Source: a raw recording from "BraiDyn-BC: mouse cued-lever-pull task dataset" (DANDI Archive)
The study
25 water-restricted, head-fixed mice were trained over 15 sessions to pull a lever with the right forelimb after a tone for water, with wide-field calcium imaging of the dorsal cortex. The collection asks how cortex-wide activity relates to movement and to changes in behaviour during learning; mice were also imaged at rest and during sensory stimulation under anaesthesia.

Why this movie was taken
It is one awake resting recording, made after the day 7 task while the mouse was satiated. No tones or rewards; the lever was free to pull. Female VGluT1-Cre::Ai162, 117 days old; GCaMP6s in excitatory neurons, imaged through intact skull (population signal, not single cells). Olfactory bulbs top, visual cortex bottom, left hemisphere left. Left panel: blue-excited fluorescence, fixed contrast. Right panel: blue minus violet dF/F (reduces blood-flow signals; some remain on vessels), against each pixel's 25th percentile in this clip, -4.6% (black) to +33.1% (white). 199 frames, 0-59.4 s, nine raw frames (30 Hz) averaged per frame, about 0.3 s; an excerpt of 18000 raw frames. Lever pulled 42.4, 52.0 s; licks 53.8-54.5 s; load-sensor movement (1 = session average) above 1 only in the 2 s bins 34-36, 42-46 and 52-56 s. No scale.

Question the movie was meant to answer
How does activity across the dorsal cortex vary in space and time at rest, and does it relate to spontaneous movement?

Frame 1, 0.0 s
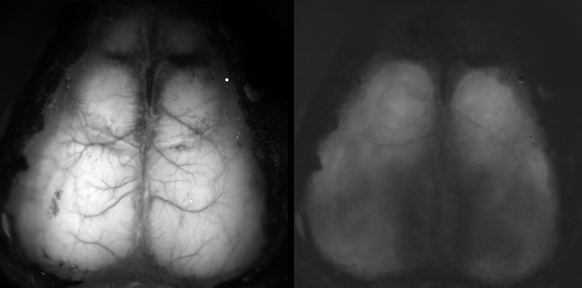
The excitatory neurons of both dorsal cortical hemispheres are active at rest, most strongly in the frontal motor areas. VGluT1-Cre confines GCaMP6s to glutamatergic neurons, where calcium entering during spiking and synaptic input raises its fluorescence. Through intact skull, each point pools many cell bodies, dendrites and axons, probably weighted toward the upper layers. GCaMP6s decays over roughly a second, so each frame also carries some recent activity. The raw fluorescence mostly maps expression and optical access, with surface vessels absorbing light; the dF/F reports change.

From front to back lie motor, somatosensory and visual areas, with retrosplenial cortex along the posterior midline. Callosal axons link the hemispheres, while thalamic and neuromodulatory inputs tie activity to arousal and movement. With no tones or rewards and a satiated mouse, the recording tests what this network does spontaneously, and whether lever pulls, licks and body movement account for it.

At this moment, frontal cortex on both sides sits roughly 10% or more above its low reference level, the lateral cortex is modestly raised, and the retrosplenial and adjacent medial parietal–visual cortex is near reference. The load sensor shows no above-average movement, so this frontal activity is not tied to a large body movement, although unmeasured whisking or facial movement could contribute.

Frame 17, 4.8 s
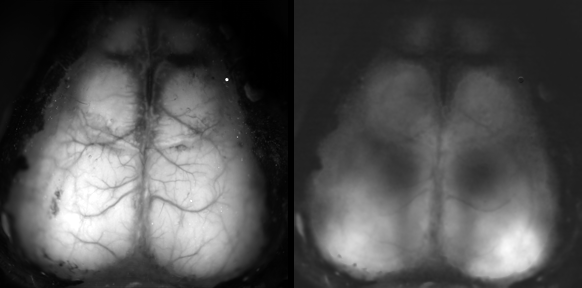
Activity alternates between frontal and posterior cortex in separate bursts rather than one smooth wave. At 0.3 s excitatory neurons in both visual cortices jump to about 17% while frontal activity halves; by 0.9 s the pattern has reversed, with frontal and medial somatosensory cortex raised and visual cortex at reference. The somatosensory part then fades while frontal activity persists near 10%. At 3.3 s both visual cortices join frontal and lateral cortex in a nearly cortex-wide burst of roughly 10–20%, and visual cortex falls below 5% by 3.9 s, fast enough for GCaMP6s that firing probably dropped sharply. Now a stronger, mainly visual burst approaches 30% dF/F on the right, and retrosplenial and midline cortex, near reference at 0.0 s, rise with it. Frontal cortex has subsided, and a medial somatosensory patch on each side, probably hindlimb–trunk, takes little part.

The near mirror symmetry fits callosal coupling or shared thalamic drive, with the stronger right visual response showing that the coupling is not strict. Retrosplenial cortex is known to be reciprocally connected with sensory cortex (PMC7438634). Load-sensor movement is only 0.3 of the session average, so large body movement is an unlikely cause; eye or whisker movements remain possible.

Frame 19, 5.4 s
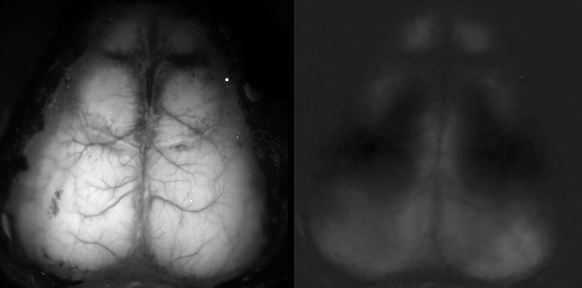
Excitatory firing has dropped across most of the dorsal cortex almost at once, ending the visual burst. Within 0.3 s frontal cortex falls close to reference and visual cortex loses much of its signal; by 5.4 s both visual cortices sit only about 5–10% up, with a slight excess remaining on the right. Because GCaMP6s decays slowly, the remaining visual signal is probably largely calcium from earlier spikes. Somatosensory cortex on both sides now dips below its 25th-percentile level, so the trough widens from the medial patch to include more lateral areas.

This bilateral drop fits loss of shared thalamic or neuromodulatory drive, or recruitment of local inhibition, though the inhibitory neurons are unlabelled and residual blood-flow signal could deepen the dip. The decline is not uniform: midline and retrosplenial cortex fade less, a weak anterolateral frontal patch emerges on each side, and the olfactory bulbs rise, possibly with sniffing. Load-sensor movement remains at or below average, so large body movement is still an unlikely cause.

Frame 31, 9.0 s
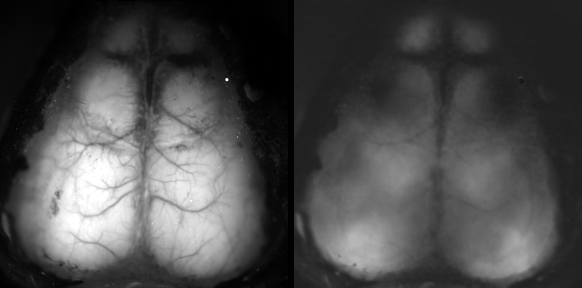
Frontal and posterior excitatory networks alternate, and then a broad posterior burst recruits most of the cortex. By 6.0 s the weak anterolateral frontal patches have grown into a brief bilateral burst of roughly 10%, while parietal, visual and retrosplenial cortex sink below reference. The patches fade by 6.6 s, and a second frontal burst near 7.8 s extends into lateral somatosensory cortex while visual cortex stays low. By 8.4 s almost everything is near reference.

Within the next 0.6 s, both visual cortices climb to about 15–20%, with raised medial somatosensory–parietal patches and olfactory bulbs, while anterolateral frontal cortex stays low. The visual peak is now stronger on the left, so the earlier right bias was not fixed. The medial patch, a trough before, is now a peak.

This alternation resembles the slow fluctuations known from quiet wakefulness. Shared thalamocortical drive could synchronise the hemispheres, with frontal and posterior circuits probably engaged in turn. The frontal bursts come while the load sensor reads about 0.3, but the posterior burst falls in an 8–10 s bin of 0.7, the highest so far. That is still below the session average, yet a small movement may have accompanied it; in other head-fixed mice brief whisking comes with whole-body twitches and pupil dilation (PMC13326863).

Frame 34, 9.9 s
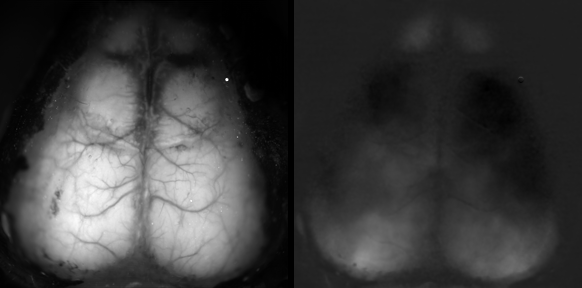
The posterior burst is ending from front to back, rather than with the near-simultaneous drop seen at 5.4 s. At 9.3 s excitatory neurons in left visual cortex still gain signal and the right holds level, while the anterolateral frontal patches fall below reference and the medial somatosensory–parietal patches begin to fade. The olfactory bulbs also peak at 9.3 s, after the medial patches, and then fade. Visual cortex declines too, leaving the left side stronger and the right weaker and more evenly spread.

The frontal trough is bilateral but deeper on the right, where by 9.9 s it extends back into lateral somatosensory cortex. The hemispheres therefore share timing but not strength. The same frontal patches burst at about 6.0 s, so they swing both above and below reference, probably as local firing and its shared inputs wax and wane.

Visual signal outlasting frontal signal could mean later firing there or just slow GCaMP6s decay from a higher peak; the left rise at 9.3 s favours some continued firing. Uncorrected blood-flow signal may deepen the trough. Load-sensor movement, 0.7 for this bin, remains below average but is not minimal.

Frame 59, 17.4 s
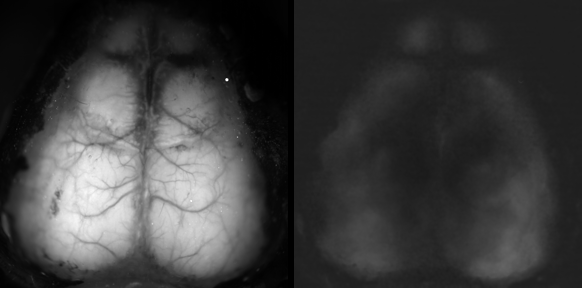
Excitatory networks pass through three short bursts, and in two of them visual cortex fires before frontal cortex. At 10.8 s both visual cortices jump, reaching nearly 20% on the right, while frontal cortex is still in its trough. By 11.1 s frontal and lateral somatosensory cortex have climbed to roughly 10–13% and visual cortex is already falling; medial somatosensory and retrosplenial cortex take little part. The lag of one 0.3 s sample fits a relay from back to front or staggered shared input. Everything returns near reference by 11.7 s.

A separate frontal burst follows at 12.0–12.3 s, about 10% on both sides and extending along lateral somatosensory cortex while visual cortex lies below reference, so frontal networks can fire without the posterior partner. It is gone by 12.9 s, and a deep posterior trough takes over.

Small somatosensory patches at 15.0 and 16.2 s, probably including barrel cortex, precede a visual burst at 16.8 s of nearly 20%, left stronger; frontal cortex again peaks 0.3 s later, more weakly. Now the lateral rim and visual cortex sit only a few percent up. The olfactory bulbs stay near or just below reference through most of these events and rise only at the end.

Load-sensor movement is 0.1–0.5, so large movement is unlikely, though whisking could contribute. Delayed blood-flow residue may deepen the posterior trough and make the midline vessel stand out.

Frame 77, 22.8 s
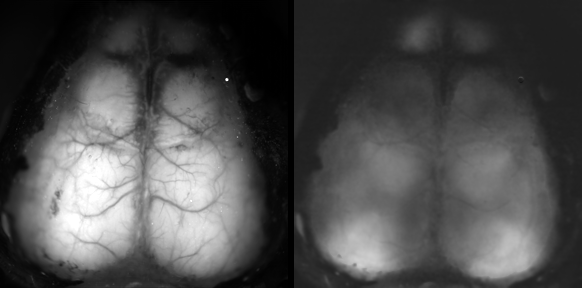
Excitatory cortex passes through another frontal burst and a widespread trough, then re-enters the posterior pattern seen at 9.0 s, this time more strongly. At 18.3 s frontal and anterolateral areas rise on both sides while medial somatosensory and parietal cortex sinks below reference. Visual cortex splits, staying up on the right but not the left. By 19.2 s frontal and lateral cortex have fallen below reference while midline areas stay near it, and a weaker frontal burst follows at about 21.0 s.

The left visual cortex then rises first, from about 21.0 s and clearly by 21.9 s, and within 0.9 s both reach over 20%, with medial somatosensory patches at about 13% and the olfactory bulbs raised. Frontal cortex rises least. A repeated spatial pattern suggests that stable connections shape the burst, while the left lead argues against a perfectly synchronous shared drive.

Load-sensor movement climbs from 0.1 in the 20–22 s bin to 0.7 in the 22–24 s bin. This is still below the session average, but the 9.0 s pattern also fell in a 0.7 bin, so a small body movement or an arousal shift probably accompanies this posterior state; the 2 s bins cannot show which came first.

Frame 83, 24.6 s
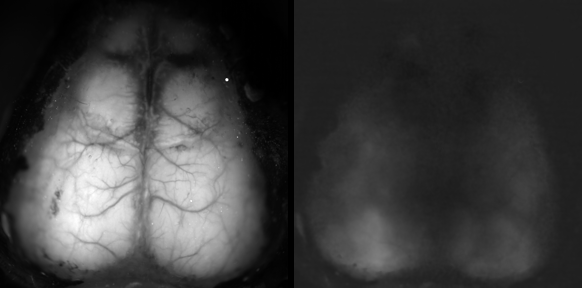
The posterior burst peaks and then shuts down from front to back, repeating the sequence seen after 9.0 s. At 23.1 s excitatory neurons in both visual cortices reach nearly 30%, with medial somatosensory patches in the mid-teens and brighter olfactory bulbs, especially the left. Anterolateral frontal cortex drops by 23.4 s as the medial patches fade, while visual cortex stays high until after 23.4 s. Its roughly one-second decline is slow enough to be largely GCaMP6s decay after firing drops.

By 24.6 s frontal, midline and retrosplenial cortex are close to reference. Most of visual cortex is still losing signal, but a small patch at the anterior edge of left visual cortex has regained it since 24.3 s, from about 7% to 10%, while no part of the right recovers, so local firing has probably resumed on one side. Raw fluorescence also dims overall, so the decline is not just a product of the violet correction.

Load-sensor movement falls from 0.7 in the 22–24 s bin to 0.2 in the next, so the burst ends about when a small movement does. That fits a movement- or arousal-linked state, although the order of cause is unknown.

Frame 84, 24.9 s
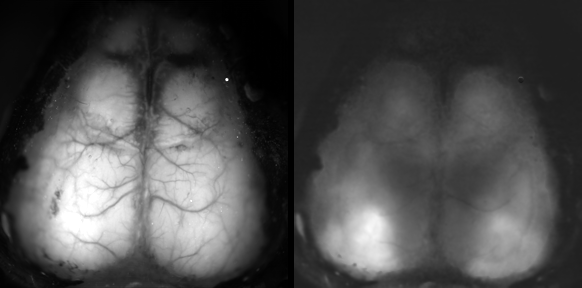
The excitatory cortex reignites abruptly, and the burst is strongest in left visual cortex. In 0.3 s the left visual signal jumps from about 12% to roughly 30%, while the right reaches only about 20%. A rise this fast needs many neurons to fire nearly together. The patch regained on the left at 24.6 s lies within the area that now bursts and looks like its leading edge, so the left side leads again, as at 21.9 s. Local recurrent excitation could have amplified activity there, with callosal or shared thalamic input recruiting the right.

This burst is not a replay of 22.8 s: frontal cortex rises from near reference to about 6–8% on both sides, but the medial somatosensory patches are now a relative trough and the olfactory bulbs stay quiet. Visual cortex can therefore pair with different partners.

Raw fluorescence brightens too, supporting a real calcium rise. Load-sensor movement is only 0.2 in this bin, against 0.7 around the burst at 22.8 s, so body movement is an unlikely cause; an eye, whisker or arousal change remains possible.

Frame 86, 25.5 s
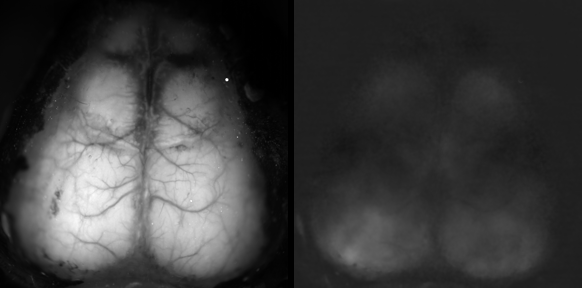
The burst that ignited at 24.9 s collapses within 0.6 s, so excitatory cortex probably fired as one brief volley rather than a sustained state. Left visual signal falls from about 30% to the mid-teens by 25.2 s and just under 10% by 25.5 s, while the right falls to about 5%. Unlike the front-to-back endings after 9.0 and 23.1 s, frontal, lateral and visual areas fade together, which resembles the drop at 5.4 s and fits loss of a shared drive or recruited inhibition.

Visual cortex loses most at its hot spots, leaving a broader, weaker signal with a residual left posterolateral focus. Lateral somatosensory cortex drops to reference and dips just below it in places on both sides, while weak frontal patches persist.

This decline is fast for GCaMP6s, so blood-flow residue may have exaggerated the swing, but similar halvings within 0.3 s followed the bursts at 3.3 and 11.1 s. Raw fluorescence also dims, supporting a real calcium fall. Load-sensor movement stays at 0.2, so the volley probably began and ended without a body movement.

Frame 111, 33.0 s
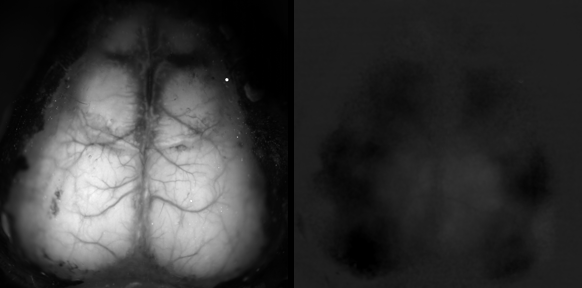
Excitatory activity moves through a series of partly separate bilateral states and ends in a widespread trough. At 26.7 s the medial somatosensory patches rise to nearly 10%, stronger on the right, along with the olfactory bulbs. By 27.9 s visual cortex dominates, and its right focus, in the high teens, exceeds the left, reversing the bias at 24.9 s. The medial patches are then a trough at 29.4 s and a peak again at 30.6 s, while retrosplenial cortex stays low. By 31.8 s activity has shifted to frontal cortex and the lateral rim.

At 33.0 s frontal, lateral somatosensory and visual cortex lie below reference, the left visual cortex by roughly 4%, while medial parietal–retrosplenial cortex stays near or slightly above it. Shared input or local excitability has probably waned outside the midline areas.

The midline vessel darkens at 26.7–27.9 s, probably a delayed blood response to the preceding bursts, and such residue could deepen this trough. Load-sensor movement remains at or below average.

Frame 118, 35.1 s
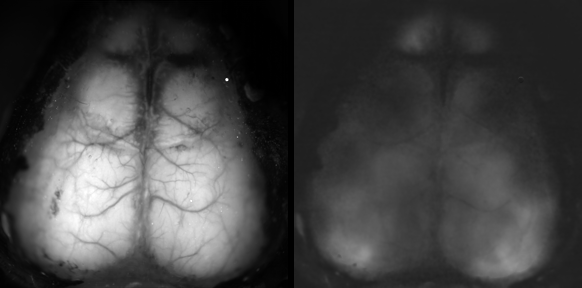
Excitatory cortex leaves the trough in a front-to-back sequence, collapses, and then rebuilds the posterior pattern, this time in a bin with above-average movement. By 33.3 s frontal cortex and the medial somatosensory patches jump together to roughly 10%. As they fade at 33.6 s, visual cortex rises, so activity shifts backward within about 0.3 s, either relayed between areas or driven at staggered times. This is the opposite order to 10.8–11.1 s, so activity has no fixed direction of travel.

By 34.2 s frontal and lateral somatosensory cortex has sunk well below reference, while small posterolateral areas stay slightly raised. The right visual focus then leads from 34.5 s, and by 35.1 s the left catches up, with both around 15%. The medial patches and olfactory bulbs rejoin, perhaps with sniffing.

The first burst precedes the 34–36 s movement bin, but the 2 s bins cannot show whether movement led the second. Similar, stronger posterior patterns at 9.0 and 22.8 s fell in bins of 0.7, so above-average movement is not required, though smaller movements may accompany this state each time.

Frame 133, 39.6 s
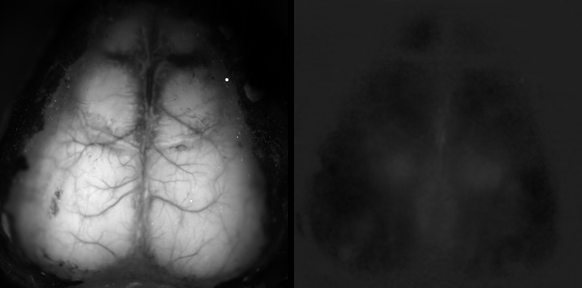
Excitatory cortex ends the posterior pattern, fires one almost cortex-wide burst that starts in visual cortex, then goes quiet. As at 9.9 s, frontal cortex falls first: anterolateral areas are below reference by 36.0 s, and by 36.6 s the trough reaches lateral somatosensory cortex, deepest on the left. Visual cortex still holds about 10%, but the olfactory bulbs have lost their signal. At 36.9 s both visual cortices jump, to over 20% on the left and nearly as much on the right, while frontal cortex reaches only about 5%. By 37.2 s frontal and lateral cortex peak at roughly 10–12% as visual signal halves; medial parietal–retrosplenial cortex joins less and the bulbs stay out. This back-to-front order, with the same partners, repeats 10.8–11.1 s and 16.8–17.1 s, suggesting a favoured route or a repeated staggered input.

By 38.1 s most areas are near or below reference and largely remain so, apart from a few percent in right visual cortex near 38.4 s, as if shared drive or local excitability stays low. Midline cortex and, by 39.6 s, faint medial somatosensory patches sit slightly above. Residual blood signal could contribute to both.

The burst falls in a 36–38 s bin of 0.7, so above-average movement was not required, but a smaller movement cannot be excluded.

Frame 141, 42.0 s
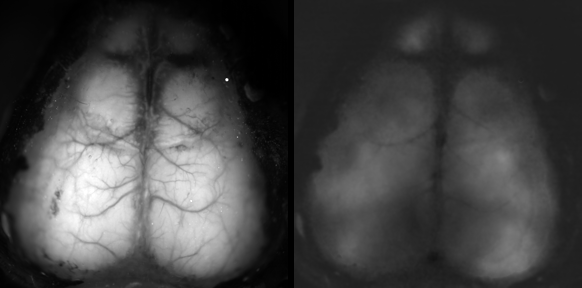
Excitatory activity builds from local somatosensory patches into a broad bilateral state just before the lever pull at 42.4 s. The medial somatosensory patches strengthen first, and by 40.5 s a left lateral patch, probably barrel cortex, joins while both visual cortices lie below reference. Visual cortex jumps to nearly 10% by 40.8 s but is below reference again by 41.4 s, while the somatosensory patches persist and the olfactory bulbs rise briefly. By 41.7 s activity spreads through frontal and somatosensory cortex; by 42.0 s the medial somatosensory patches are near 10%, visual cortex climbs again, more on the right, and the bulbs rise too, while retrosplenial and adjacent medial posterior cortex stays lower.

The spread begins in a bin of 0.8, below the session average but above most of this clip, so it could reflect preparation, rising arousal or small whisker and postural movements. In other mice making self-initiated lever pulls, limb somatosensory cortex carried the most information about the coming pull (PMC9671502). The sharpest somatosensory focus here, probably near limb cortex, is on the right, whereas the pulling right forelimb is represented mainly on the left; this is not simply a signal for that limb. Darkened vessel outlines at 42.0 s suggest blood-flow residue on top of the calcium rise.

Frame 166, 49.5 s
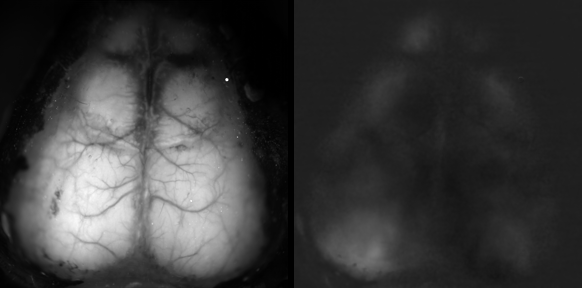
Excitatory cortex reaches a strong bilateral posterior burst at the lever pull, repeats it at lower strength, then falls into a posterior trough. The rise is under way by 42.3 s and peaks at 42.6–42.9 s, within half a second of the pull, with the medial somatosensory patches and visual cortex all near 20%. The olfactory bulbs peak slightly later, at 43.2 s, as anterolateral frontal cortex falls. The somatosensory part exceeds that at 9.0 and 22.8 s, where the load sensor read 0.7 rather than 1.2, so limb and postural feedback or arousal probably boosted an existing pattern. The near symmetry, with only a slight left excess, argues against a signal from the right forelimb alone.

The burst fades over about 1.5 s, somatosensory cortex faster than left visual cortex. At 45.0 s, still in the 42–46 s movement bins, a second burst lifts both medial patches to about 14%, with lateral somatosensory and visual cortex near 10% and the bulbs peaking 0.3 s later. Activity then shifts to frontal and lateral cortex by 47.1 s, and visual and retrosplenial cortex sinks slightly below reference by 48.3 s; delayed blood-flow residue could contribute.

At 48.9 s frontal, anterolateral and lateral somatosensory cortex burst together to roughly 7–9%. As they fade, left visual cortex holds roughly 10% while the right stays near reference, outside any above-average movement bin.

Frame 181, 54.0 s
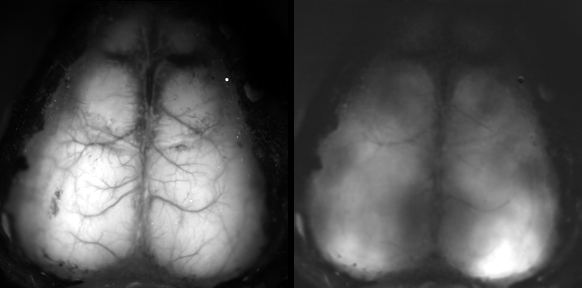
Excitatory cortex repeats the somatosensory–visual pattern around the second lever pull, then fires an almost cortex-wide burst as licking begins. Around 50.1 s frontal and lateral areas rise with left visual cortex, while right visual cortex stays near reference and medial parietal–retrosplenial cortex sinks below it; by 51.0 s most of this has faded. Faint medial somatosensory patches appear by 51.6 s, before the 52.0 s pull, and reach about 12% on both sides at 52.5 s, with visual cortex at about 15% and weakly raised olfactory bulbs. As after the first pull, this symmetry fits postural feedback or arousal better than a right-forelimb signal alone.

Most areas fade by 53.4 s, but right visual cortex stays above 10%, before the first lick at 53.8 s. By 54.0 s its focus reaches the display limit, about 33%, against roughly 20% on the left. Anterolateral frontal cortex, recorded as active around licking in other mice (PMC10255067), is not the peak, and in a later task session of this same mouse licking bouts raised frontal cortex far more than visual cortex. So arousal, body movement or visual input probably contributes here. The bulbs stay out. Dark vessels suggest some blood-flow residue, but raw fluorescence brightens too.

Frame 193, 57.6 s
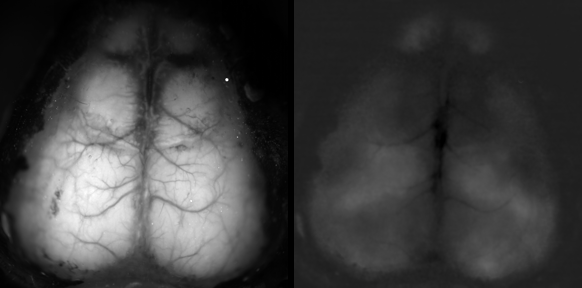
The licking-associated burst grows into the longest strong active state seen in this clip, then shuts down within about 1.2 s. By 54.6 s excitatory neurons in both visual cortices and the medial somatosensory patches are above 20%, with the right visual focus still at the display limit, and the olfactory bulbs have now joined, climbing to about 10% on the left by 55.5 s. This pattern holds until 56.4 s, too long for GCaMP6s decay alone, so firing probably continued almost 2 s after the last lick. Anterolateral frontal cortex sinks to a few percent, and retrosplenial cortex rises only to about 7–11%. Sustained arousal, postural feedback and perhaps sniffing are therefore likelier than a lick motor signal, and the 54–56 s bin holds the clip's largest body movement, 2.4 times the session average.

The hemispheres even out as the right visual excess fades. Activity at 56.4 s slightly outlasts the above-average movement bins, although the 56–58 s bin, at 0.8, is still well above this clip's typical level. It then declines almost everywhere, leaving about 5% in somatosensory cortex and a right posterolateral band by 57.6 s. The midline vessel darkens from 56.4 s, probably a delayed rise in blood volume. Raw fluorescence also dims, supporting a real calcium fall.

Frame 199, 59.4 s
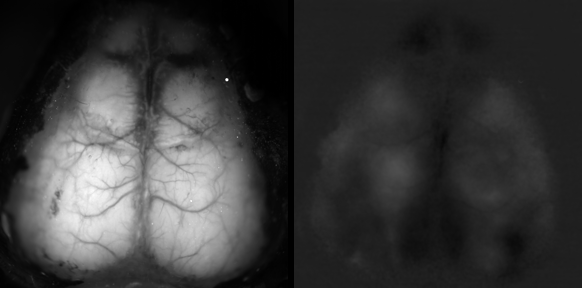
The excitatory cortex falls from its long active state into a weak, patchy one, with visual cortex going from the strongest area to a trough. By 57.9 s both visual cortices are back at reference, dipping below it in places, and activity has contracted to the medial somatosensory patches, at roughly 5–7% on both sides, and a band behind them, while lateral somatosensory cortex, probably including barrel cortex, dips. The patches rebound slightly at 58.2 s. Left visual cortex sinks furthest at 59.1 s and has partly recovered by 59.4 s. The olfactory bulbs also go from raised to below reference, as faint anterolateral frontal patches appear.

The left medial patch persists while the right flattens, so local firing probably continues on one side after shared drive wanes. Falling arousal or inhibition after prolonged firing could explain the visual trough, although delayed blood-flow residue may deepen it; the midline vessel is still recovering.

Across the clip, medial somatosensory, visual and olfactory-bulb activity rises and falls with body movement in 2 s bins (rank correlations about 0.55–0.65), whereas frontal activity hardly does (0.24). The posterior pattern can occur below the session average, but mostly when some movement is present, while brief volleys such as 24.9 s need none. Movement or the arousal that comes with it probably sets how strongly posterior networks engage, without explaining every burst.

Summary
Excitatory neurons of the dorsal cortex work as linked bilateral networks, probably coordinated by callosal connections, shared thalamic input and arousal. GCaMP6s reports their pooled calcium, with slow decay. Matching areas on the two sides rose and fell closely together (correlations of 0.93 or more). At rest they shifted among a few recurring patterns. Frontal cortex was active at 0.0 s and burst again, often with lateral cortex, near 6.0, 12.3, 18.3 and 48.9 s. A posterior pattern, with visual cortex, medial somatosensory patches and olfactory bulbs rising together, appeared at 9.0, 22.8 and 35.1 s. It often ended with frontal cortex falling first, as at 9.9 s, whereas other bursts collapsed almost everywhere at once (5.4, 25.5 s). Broad bursts came at 3.3, 24.9 and 37.2 s, and broad troughs at 33.0 and 38.1 s. In three bursts visual cortex peaked one 0.3 s sample before frontal cortex (10.8, 16.8, 36.9 s); at 33.3 s the order reversed. Activity was already spreading by 42.0 s, before the first lever pull, and the posterior pattern peaked just after both pulls (42.6, 52.5 s). The longest strong state began around licking and lasted until 56.4 s, leaving weak, patchy activity at 59.4 s.

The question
Partly answered. The movie clearly shows that resting activity varies within fractions of a second, is largely bilateral but unequal between sides, and moves among frontal, somatosensory and visual combinations (0.0, 9.9, 25.5, 42.0 s). It also relates to movement, unevenly across areas: in 2 s bins medial somatosensory, visual and bulb activity followed the load sensor (rank correlations about 0.55–0.65), while frontal activity hardly did (0.24). Two other resting mice showed the same order more weakly. The strongest state accompanied the largest movement and licking (54.0–56.4 s), posterior bursts surrounded both pulls, and those at 9.0 and 22.8 s fell in bins that were below the session average but raised for this clip (0.7). The 24.9 s burst came with almost no movement (0.2). Movement, or arousal with it, probably modulates or prolongs posterior states rather than being required for every burst. Two pulls, one lick bout, 2 s movement bins, no face or pupil measure here and residual blood-flow signal prevent a causal answer.

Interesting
1. The olfactory bulbs often rose with the medial somatosensory–visual pattern, sometimes peaking 0.3–0.6 s later (9.3, 43.2, 45.3 s), but stayed out at 24.9 and 37.2 s. Sniffing or arousal could join them selectively. Moderately sure of the association, unsure of the cause; record respiration, whisking and pupil, and calculate lagged correlations over the full session.

2. Visual cortex changed its stronger side: right at 4.8 s, left at 9.0, 24.9 and 50.1 s, right again at 54.0 s. Local excitability, eye movements or stray light could bias a shared drive. Fairly sure of the switching; track both eyes, repeat in darkness, and silence one visual cortex to test callosal recruitment.

3. The posterior pattern often ended with an anterolateral frontal trough (9.9, 23.4, 36.0 s), unlike the simultaneous collapse at 25.5 s. This could mean different shutdown mechanisms: local inhibition versus lost common input. Low to moderate confidence, given indicator decay and blood-flow residue; record cortical spikes, interneurons and thalamus at raw frame rate. Electrophysiology would also exclude epileptiform discharge as a cause of the abrupt 24.9 s volley; such events in some other GCaMP6 lines are largest in anterolateral cortex and weak in visual cortex (PMC5604087), so a volley strongest in visual cortex fits them poorly.

